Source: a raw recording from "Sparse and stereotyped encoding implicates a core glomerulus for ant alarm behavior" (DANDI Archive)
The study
The authors image odour-evoked calcium in the antennal lobe, the brain's first smell centre, of living clonal raider ants (Ooceraea biroi), to ask how alarm pheromones are represented across its glomeruli and how alike this is between individuals. Ants were given alarm pheromones, general odorants or paraffin oil (negative control).

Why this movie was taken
It is one of many recordings, from the bilateral imaging set; it was not chosen for what it shows and may be uneventful. A 91-day-old adult worker (ObirOrco-QF2, 15xQUAS-GCaMP6s, ie1-DsRed) expresses GCaMP6s in olfactory sensory neurons, whose axons end in glomeruli; brightness rises with calcium. 48% 4-methyl-3-hexanol is given from 2.3 to 7.3 s. Both lobes are in view, one above the other; right is anterior. Left panel: fluorescence, dim planes brightened. Right panel: largest rise among planes over the first two volumes, black 0% or less to white +191%; falls are not shown. Movement or depth drift can also make speckle, patches or bright edges there. Two-photon, maximum projection of 8 planes, 35-140 µm deep, so depth is lost. 40 volumes, about 1.2 s apart, 0 to 47.18 s; 0.77 µm per pixel. Sideways shifts cancelled; bleaching not corrected.

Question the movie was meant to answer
Does calcium signal in either lobe change around the odour, and if so where, when and how similarly in the two lobes?

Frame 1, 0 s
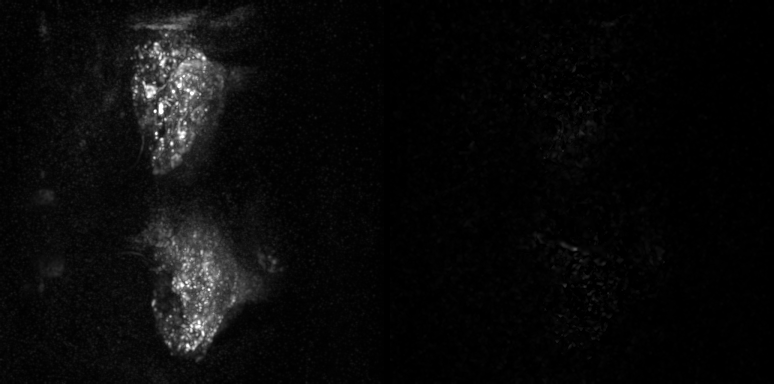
The antennal lobes are at rest, before any odour. Olfactory sensory neurons in each antenna send axons through the antennal nerve into the lobe on their own side, where they end in glomeruli. In insects generally, neurons carrying the same odorant receptor, which works with the co-receptor Orco, tend to converge on the same glomerulus; this ant has about 500 of them [PMC11265976]. An odour that opens these receptors depolarises the neurons, calcium enters their terminals as they release transmitter, and GCaMP6s brightens. The signal therefore reports the sensory input to the lobe, not the output of its projection neurons.

The experiment will deliver 4-methyl-3-hexanol, an ant alarm pheromone one carbon shorter than 4-methyl-3-heptanol, part of this species' own putative alarm blend [PMC9941220], and ask whether it recruits a few glomeruli or many, and matching ones on both sides.

Both lobes already glow with fine bright points, probably axon terminals and branches with resting indicator, and a dimmer extension at the anterior side of each probably marks where the antennal nerve enters. The rise map is nearly empty, as expected when this volume is part of its own baseline. Its faint speckle, and a short streak along the midline-facing edge of one lobe, look more like slight movement than glomerular activity.

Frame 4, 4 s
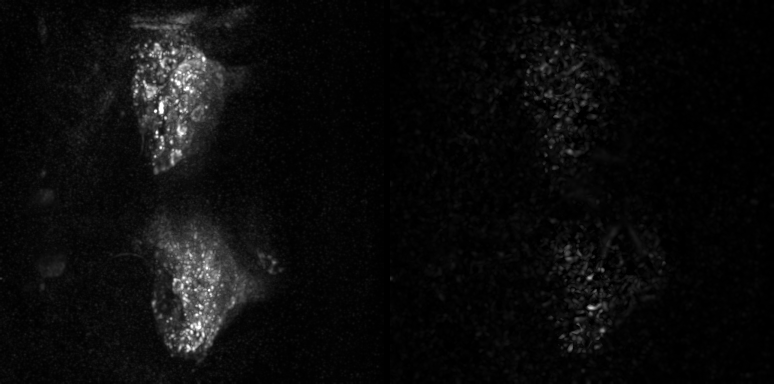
The odour has now been on for just over a second, yet neither lobe shows a clear glomerular response. An activated glomerulus should brighten as one compact, rounded patch, because the many sensory axons that end in it usually share a receptor and load with calcium together. Instead, both lobes gain fine grains of rise across most of their area, with a few brighter spots in one lobe and one near the midline-facing tip of the other.

The grain was already growing in the volume that began about when the odour did. With it come thin streaks, including two beside the lobe, while the fine fibres on that lobe's midline-facing side fade and a rounded outline sharpens in the other. Together these suggest that the brain is shifting slightly in depth, bringing different terminals into focus. The brightest spots could include early calcium entry, but only rises that persist and fill a glomerulus would show that.

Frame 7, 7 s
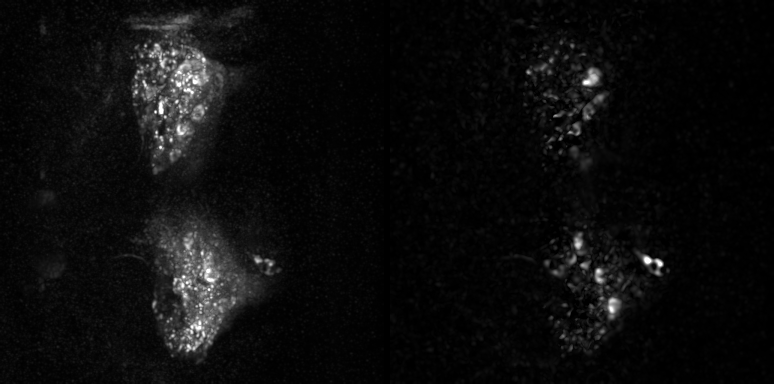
The sensory terminals in both lobes now respond, but in only a few places. By about 6 s compact, rounded patches emerge on the anterior side of each lobe, and they strengthen in the same places at 7 s, as activated glomeruli should. This looks like calcium loading in axons that probably share a receptor. The sharp grains and streak that flared in one lobe at 5 s had largely faded by then, so they were probably movement, and the earlier bright spots mostly did not become these patches.

The two lobes respond together. Each has a strong patch near its anterior edge, at a similar distance from the midline, with weaker ones closer to it, which is suggestive of matching glomeruli. The patches first appear some 2.5 to 4 s after the logged odour onset, far slower than receptor neurons usually react. Most of that lag is probably odour delivery: a similar olfactometer used on this species takes 3 s to redirect air through the odour vial [PMC11265976].

A small cluster anterior to one lobe also brightens sharply at 7 s, with no visible partner across the midline. Its identity is uncertain, but a depth shift is the likelier cause, because the same cluster also flashes in this ant when paraffin oil alone is given.

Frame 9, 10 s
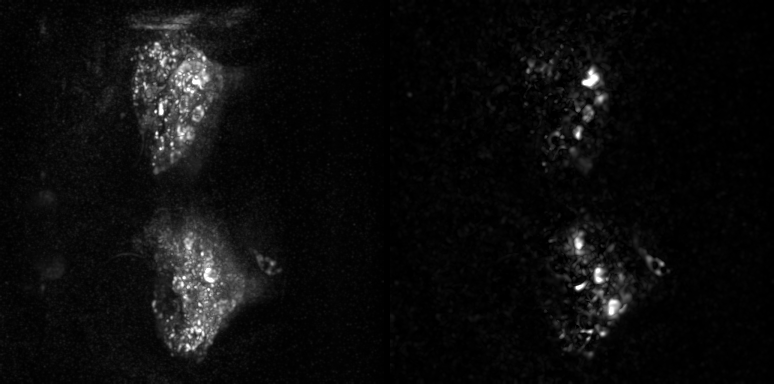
The sensory input to both lobes is still strengthening, although odour delivery ended at about 7.3 s. The glomerular patches seen earlier hold their places. The strongest in one lobe, and the middle one in the other, grow brighter by 10 s, while a patch nearer the midline in the first lobe becomes compact at 8 s and stays. Persistent filling of the same few rounded territories strengthens the case for calcium in receptor-specific axon terminals. The continued rise probably combines late odour arrival or lingering odour with GCaMP6s's slow kinetics, so it need not mean prolonged firing.

Each lobe now has a sparse row from near its anterior edge toward the midline, roughly mirrored but unequal in strength. Matching glomeruli are plausible, but depth is lost.

The cluster anterior to one lobe nearly vanishes at 8 s and partly returns as thin rims at 10 s, which favours movement over an odour response. Sharp new streaks in that same lobe at 10 s are likewise suspect.

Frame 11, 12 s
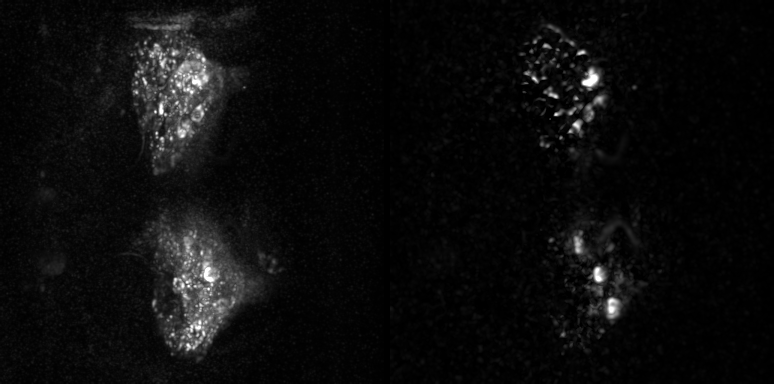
The sensory terminals remain loaded with calcium nearly 5 s after odour delivery ended, but their response has mostly stopped growing. The strongest patches on the anterior side of each lobe keep their places and compact shapes. The patch nearest the midline weakens by 12 s in the lobe with the anterior cluster, which could be early calcium clearance or a change of focus. Lingering odour, continued firing and slow GCaMP6s decay could each sustain the rest; these frames cannot separate them.

At 12 s the brain probably shifts again. In the other lobe, sharp grains flare across the posterior part within one volume. Its strongest anterior glomerulus barely moves, but its patch nearest the midline changes shape and lies about 6 µm farther from the midline, so that lobe is stretching or tilting rather than moving as one block. At the same time the anterior cluster dims, and a faint curved band appears beside each lobe, outside the glomeruli. These bands may be sheath or tracheae entering focus; their rough symmetry does not make them an odour response. The streaks at 10 s were gone by 11 s, supporting movement there too.

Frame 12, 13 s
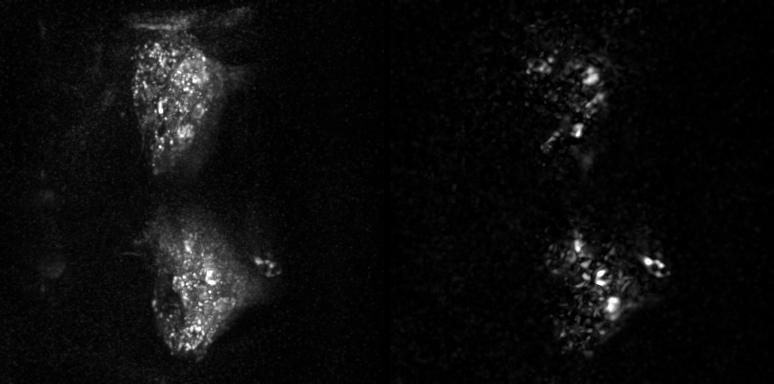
The sensory terminals in both lobes still hold raised calcium in the same few glomeruli almost 6 s after odour delivery ended, so this interval shows persistence, not new recruitment. In the lobe with the anterior cluster, the patch nearest the midline is compact and bright again at 13 s. Its weakening at 12 s was therefore more likely a change of focus than early calcium clearance. The neighbouring patch turns from a filled spot into a crescent while grains spread around it, so this apparent shape change is probably also movement.

The brain seems to shift again: the posterior grains in the other lobe largely fade, its displaced midline-facing patch returns to its place, and both curved bands disappear within one volume. The anterior cluster returns sharply as small rings with dark centres, in the fluorescence as well as the rise map. These could be cut tubes such as tracheae. Cell bodies with indicator excluded from their nuclei are less expected, because this line expresses GCaMP6s specifically in olfactory sensory neurons [PMC11265976], whose cell bodies lie in the antennae. The cluster's repeated abrupt reappearance, without a partner across the midline, fits refocusing better than odour-evoked calcium.

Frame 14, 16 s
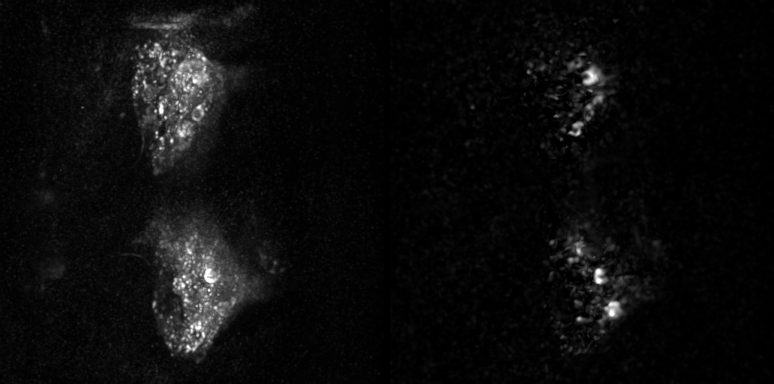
The sensory terminals stay calcium-loaded in the same few glomeruli more than 8 s after odour delivery ended, but not all at the same level. The strong patch near the anterior edge is still close to its maximum in the lobe with the anterior cluster, and at about four-fifths of it in the other. Persistence this long is harder to explain by slow GCaMP6s decay alone, so lingering odour or continued firing probably keeps calcium entering.

Focus and calcium clearance are now mixed. The middle patch beside the strong one in the lobe with the anterior cluster fills at 15 s, then is a crescent again at 16 s. It may be a glomerulus whose sensory axons end mainly in its outer shell, as in honeybees [PMC4148592], cut at slightly different depths. The midline-facing patch of that lobe fades at both 15 and 16 s, to about three-fifths of its peak. The anterior cluster fades with it by 16 s, so refocusing contributes, but a drop over two volumes could also be the first real clearance. Sharp grains at that lobe's far side last only one volume. In the other lobe, the patch nearest the midline thins into a ring, probably because of focus.

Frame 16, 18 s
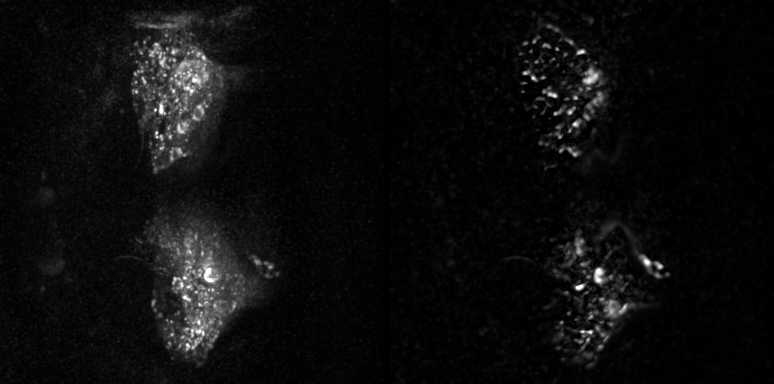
The sensory terminals keep their calcium raised in the same few glomeruli about 11 s after odour delivery ended, but the response is now declining, unevenly. At 17 s, when the brain is fairly still, both lobes show their sparse rows clearly, and the strong patch near each anterior edge is dimmer than at 16 s, by nearly a third in the lobe with the anterior cluster and by about an eighth in the other. At 18 s the first weakens further while the second holds. The middle patch in the lobe with the cluster stays near its maximum throughout. Such differences between neighbours suggest calcium clearing at different rates as firing subsides, though focus shifts at 18 s and could exaggerate them.

That shift affects both lobes within one volume: sharp grains spread across them, a streak lines one lobe's anterior margin, and the curved bands return. The middle patch in the lobe with the anterior cluster fills at 17 s and is a crescent again at 18 s, repeating its focus-dependent shape. The band beside that lobe now runs into the anterior cluster, suggesting one continuous structure, perhaps a branching trachea or a bundle of neurites, rather than an activated glomerulus.

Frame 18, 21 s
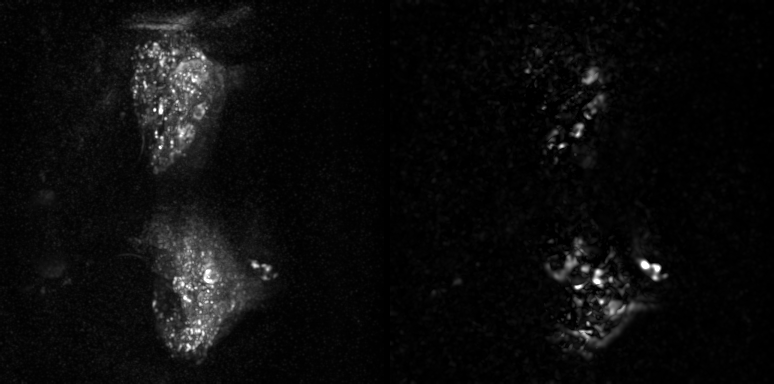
The sensory terminals still hold calcium in a sparse set of glomeruli more than 13 s after odour delivery ended, though the response is probably slowly declining. In the lobe without the anterior cluster, the grains shrink at 19 s and mostly vanish by 21 s, leaving the familiar row from near the anterior edge toward the midline. Its strongest patch is dimmer than at 16 s even in this cleaner view, which supports gradual calcium clearance as input subsides, although a depth difference could contribute.

The other lobe is less readable. Its strong anterior patch becomes diffuse at 21 s, while a streak sharpens along its outer anterior margin and broad patches appear on its posterior, midline-facing side. These arrive together within one volume, so tilt or local brain movement is likelier than late recruitment. The anterior cluster brightens as its curved band fades, so the two do not simply rise together; refocusing remains the likelier cause.

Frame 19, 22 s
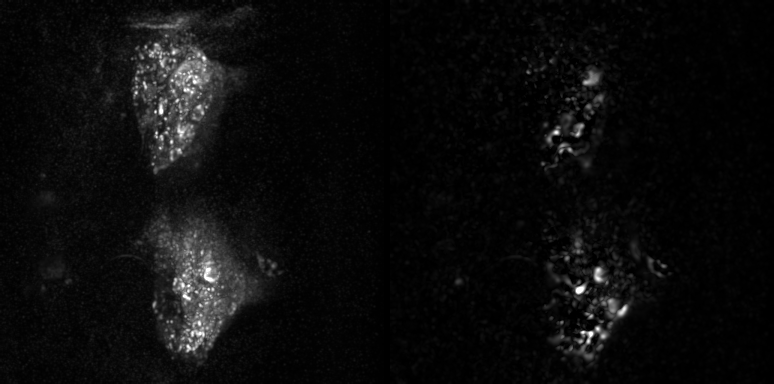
The sensory terminals still hold calcium in a few of the same glomeruli about 15 s after odour delivery ended, and no new recruitment is convincing. Clearance is clearly uneven. In the lobe with the anterior cluster, the middle glomerulus keeps about three quarters of its peak rise, while the strong anterior patch is below half and the midline-facing one near a third. Neurons with different receptors may stop firing, or adapt, at different rates. In the other lobe the strong anterior patch is at about half, and the patches between it and the midline change little since 21 s; thin wavy lines and a faint ring appear around the midline-facing one. Such lines probably trace glomerular borders or fibres displaced by movement.

In the lobe with the cluster, the broad posterior patches largely fade within one volume, strengthening the view that they were refocused tissue. The middle glomerulus returns as a compact crescent, and the strong anterior patch remains diffuse beside a short bright edge. A thin spot posterior to the crescent fills and brightens; with grains spreading around it, focus is a likelier cause than renewed firing. The anterior cluster shrinks to dim rims, as in earlier shifts, so it still does not behave like an odour response.

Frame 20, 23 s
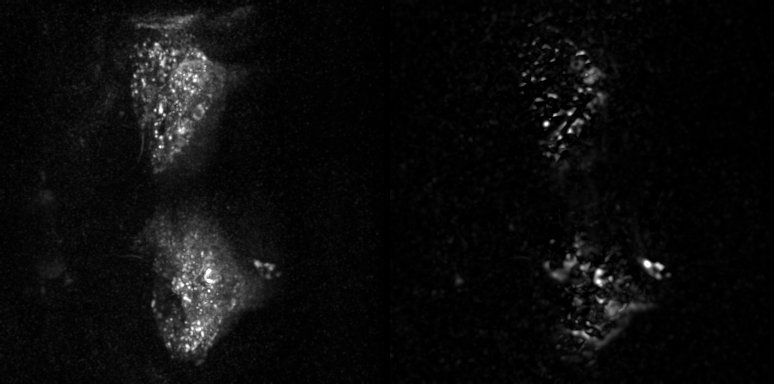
The sensory terminals still hold calcium in a few familiar glomeruli nearly 16 s after odour delivery ended, but movement now hides most of the response's time course. In the lobe with the anterior cluster, the middle glomerulus keeps its crescent and the strong anterior patch stays diffuse. The bright spot posterior to the crescent is gone within one volume, faster than GCaMP6s normally decays, which supports the earlier reading that it was refocused tissue.

That lobe has largely returned to its appearance at 21 s: the broad posterior, midline-facing patches are back, the outer anterior margin is lined by a band, and the anterior cluster brightens as its curved band fades. This recurring combination suggests the brain is moving between similar positions, perhaps driven by haemolymph pumping or muscle contraction.

In the other lobe, many slanted grains break up the glomerular row, and its anterior patch looks weaker. Local displacement is likelier than sudden calcium clearance.

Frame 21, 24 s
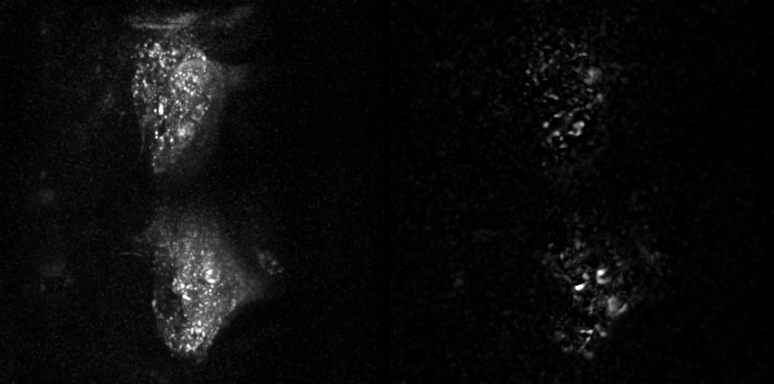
The sensory terminals keep raised calcium in the same few glomeruli about 17 s after odour delivery ended, and this interval adds no recruitment. In the lobe with the anterior cluster, the crescent-shaped middle glomerulus and the diffuse anterior patch stay put while the tissue around them changes. Their persistence across different focal positions is good evidence that they carry real, long-lasting calcium.

That lobe now returns to its 22 s arrangement: the spot posterior to the crescent is bright again, while the broad posterior patches, the outer margin band and the anterior cluster all fade together. A spot that is bright, absent and bright again in successive volumes fits the brain rocking between two positions better than repeated firing. At one volume per 1.2 s, a faster pulsation could also appear as this alternation.

In the other lobe, the slanted grains shrink, leaving a weak anterior patch and a small ring-like one nearer the midline. The anterior patch's dimness fits slow calcium clearance, but focus could still contribute.

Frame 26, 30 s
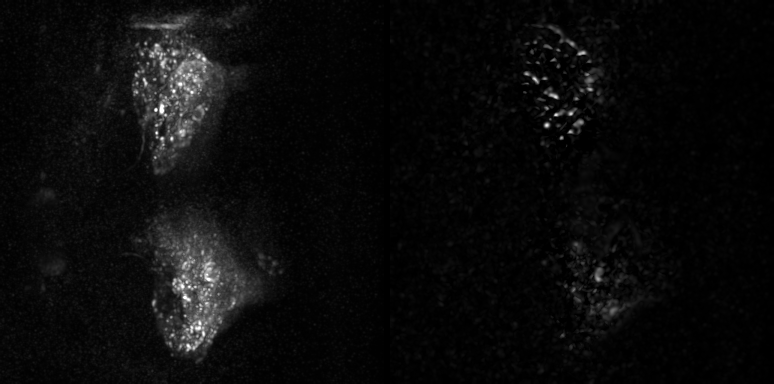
The sensory terminals continue to clear calcium in both lobes, about 23 s after odour delivery ended. In the lobe with the anterior cluster, the middle glomerulus fills at 25 s, then loses about two fifths of its rise by 30 s, when it is a smaller, dimmer crescent. The strong anterior patch, already down to about a third of its peak at 25 s, fades to a faint diffuse area. Their decline over several seconds contrasts with the one-volume flicker of refocused tissue and fits falling sensory input. Drift in depth and uncorrected bleaching could add to it.

The other lobe shows the same trend in its quieter views: its anterior patch and the one nearest the midline are clear at 25 s but weaker at 29 s. At 27-28 s and again at 30 s, slanted grains and a line along its outer margin appear, so movement masks the glomeruli.

A tiny round spot nearby stays bright throughout. It is much smaller than the glomerular patches, so it may be one axonal swelling or a displaced fibre.

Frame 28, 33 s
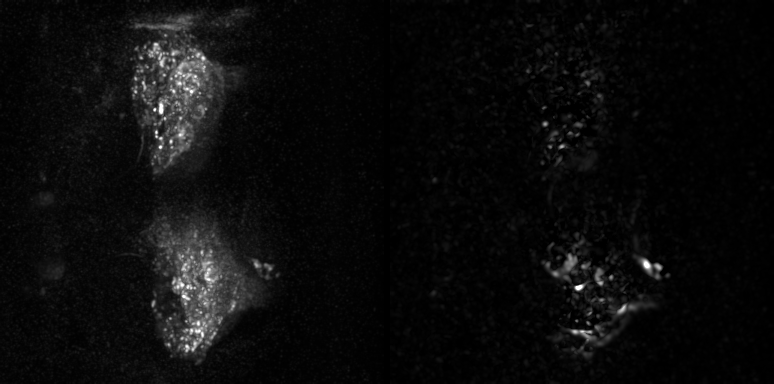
The sensory terminals have cleared most of their odour-evoked calcium by about 25 s after delivery ended, except in one glomerulus. In the lobe with the anterior cluster, the middle glomerulus is slightly fuller at 31 s and still has more than a third of its peak rise at 33 s, so its shrinking by 30 s was partly a change of focus. The anterior patch of that lobe is down to about a fifth and only faint at 31 s. In the other lobe, the grains and margin line vanish by 31 s, leaving weak traces where the anterior glomeruli were. The slower loss in one glomerulus probably reflects longer firing of its receptor neurons.

At 33 s the brain probably shifts again, mainly on the side with the anterior cluster. Within one volume the broad posterior, midline-facing patches, outer margin band and cluster all return, without matching partners, arguing against late recruitment. A bright spot posterior to the middle glomerulus appears with them. If it is the spot that earlier alternated with them, rocking between just two positions is too simple. A faint curved strand meets the bright cluster, favouring one continuous structure.

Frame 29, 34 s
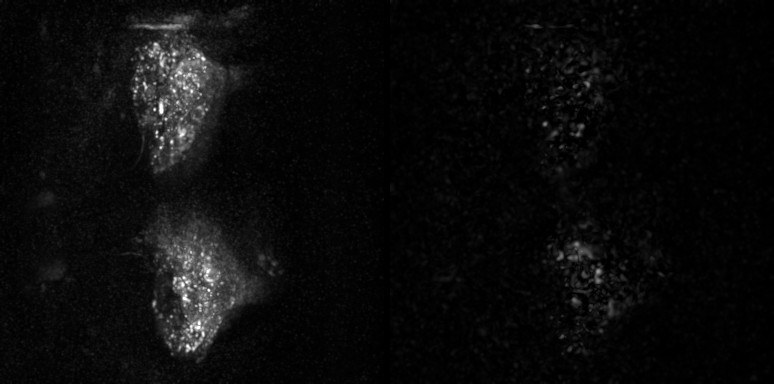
The sensory terminals keep a little odour-evoked calcium about 27 s after delivery ended, and most of what flared at 33 s was not neural activity. In the lobe with the anterior cluster, the spot posterior to the middle glomerulus, the outer margin band and the cluster's strong rise all disappear within one volume, too fast for ordinary GCaMP6s decay. The cluster remains as dim rings in the fluorescence, so it has probably just moved out of focus.

The middle glomerulus stays in place as a small crescent, which supports residual calcium in its axons. A faint, diffuse area nearer the anterior edge may be the remnant of the strong patch, though focus could have revealed it. The broad posterior patch fades as well, and a diffuse area appears about 11 µm away, within about 3 µm of where the midline-facing glomerulus of the row responded earlier. It is therefore more likely a different structure coming into focus, possibly that glomerulus with a little residual calcium, than the same patch displaced.

The other lobe shows only weak grains and small persistent spots, with no matching change.

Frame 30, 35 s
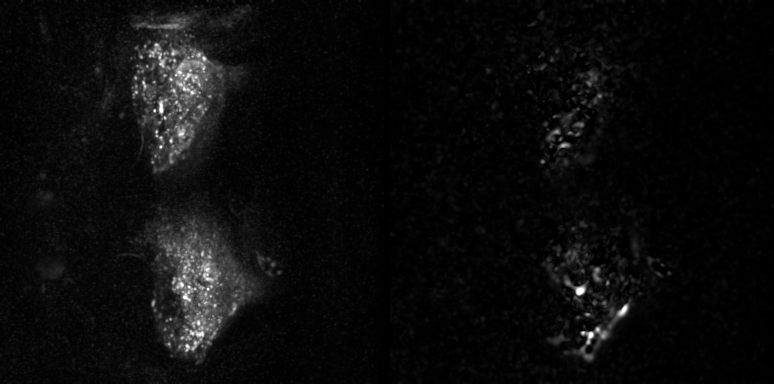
The sensory terminals show no convincing new odour response about 28 s after delivery ended; the strong rises here are most likely tissue moving back into focus. In the lobe with the anterior cluster, the middle glomerulus keeps its small crescent in the same place, still consistent with a little residual calcium in its axons. Around it, the spot posterior to the crescent and the outer margin band flare within one volume, while the broad posterior patch breaks into faint grains and the anterior cluster gains only thin rims.

This new pairing shows that these structures do not always rise together, so the lobe is probably tilting or deforming as well as changing depth. The spot now has a tail curving along a dark, rounded area, suggesting a swelling on a fibre at a glomerular border rather than a filled glomerulus.

In the other lobe, slanted grains return toward the midline as a rounded outline sharpens in the fluorescence, so it has probably moved too.

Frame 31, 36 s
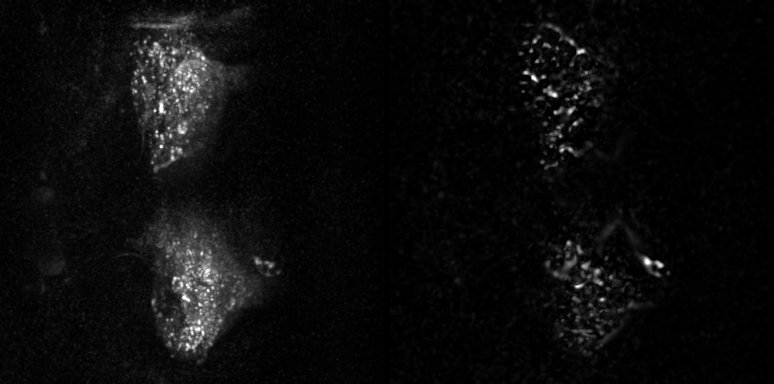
The sensory terminals show no convincing new response about 29 s after odour delivery ended; both lobes have most likely moved again. In the lobe with the anterior cluster, the middle glomerulus keeps its small crescent in the same place amid new grains, still consistent with a little residual calcium, though focus affects it too. The bright spot posterior to it shrinks to a thin arc and the outer margin band nearly vanishes, while the posterior, midline-facing patches strengthen and the cluster flares as bright rings, all within one volume.

The faint curved bands return beside both lobes and one meets the cluster, as at 18 s. That supports a continuous structure, perhaps trachea or neurites, entering focus.

In the other lobe, sharp rises spread across the posterior part and outline rounded dark gaps. These probably trace fibres displaced along glomerular borders, since recruited glomeruli should fill rather than be edged. The glomeruli that answered the odour do not clearly brighten there.

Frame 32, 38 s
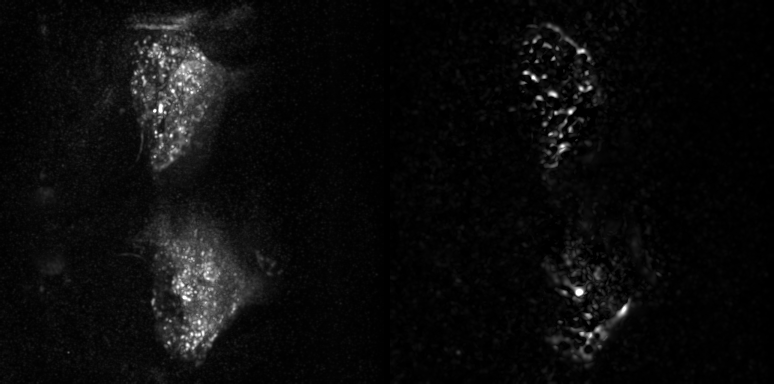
The sensory terminals show no convincing new odour response about 30 s after delivery ended; both lobes have most likely moved again. In the lobe with the anterior cluster, the middle glomerulus fades to a faint, rounded patch in the same place, with about a quarter of its peak rise left. That fits continued slow calcium clearance that is not yet complete, though focus could also soften it.

Just posterior to it, the thin arc seen at 36 s becomes an intense small spot with a tail, while the outer margin band brightens. Meanwhile the posterior, midline-facing patches, the cluster and the curved bands nearly vanish within one volume. This repeats the spot-and-band pairing of 35 s, so the lobe has probably returned to a similar tilt. The spot is compact and could hold real calcium, but its recurrence with the non-glomerular band makes refocusing likelier; both also flash together in this ant when paraffin oil alone is given. Toward the far side, bright strands edge dark, rounded gaps, as displaced fibres at glomerular borders might.

In the other lobe, slanted grains and a thin line along the outer margin persist, without a matching spot.

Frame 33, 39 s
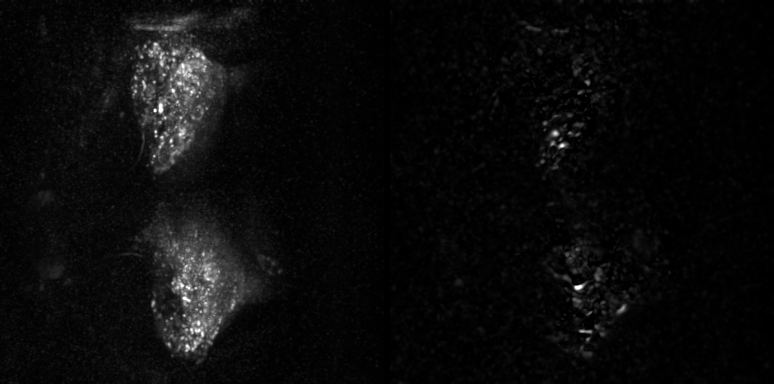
The sensory terminals show no convincing new odour response about 32 s after delivery ended; the brain has most likely shifted back toward its baseline position. In the lobe without the anterior cluster, most slanted grains and the outer margin line vanish within one volume. Such a collective loss is too fast for ordinary GCaMP6s decay, supporting the view that they were displaced fibres. Only faint, diffuse areas remain toward its anterior side, so little odour-evoked calcium can be read there. Two small spots persist or strengthen toward the midline, beside a dark, rounded gap; they could be axonal swellings, but they do not fill a glomerulus.

In the other lobe, the intense spot shrinks to a thin arc as the margin band weakens, repeating the change from 35 to 36 s. This time the cluster does not flare, so that pairing is not fixed. The middle glomerulus stays as a faint patch, perhaps residual calcium, with no clear further loss.

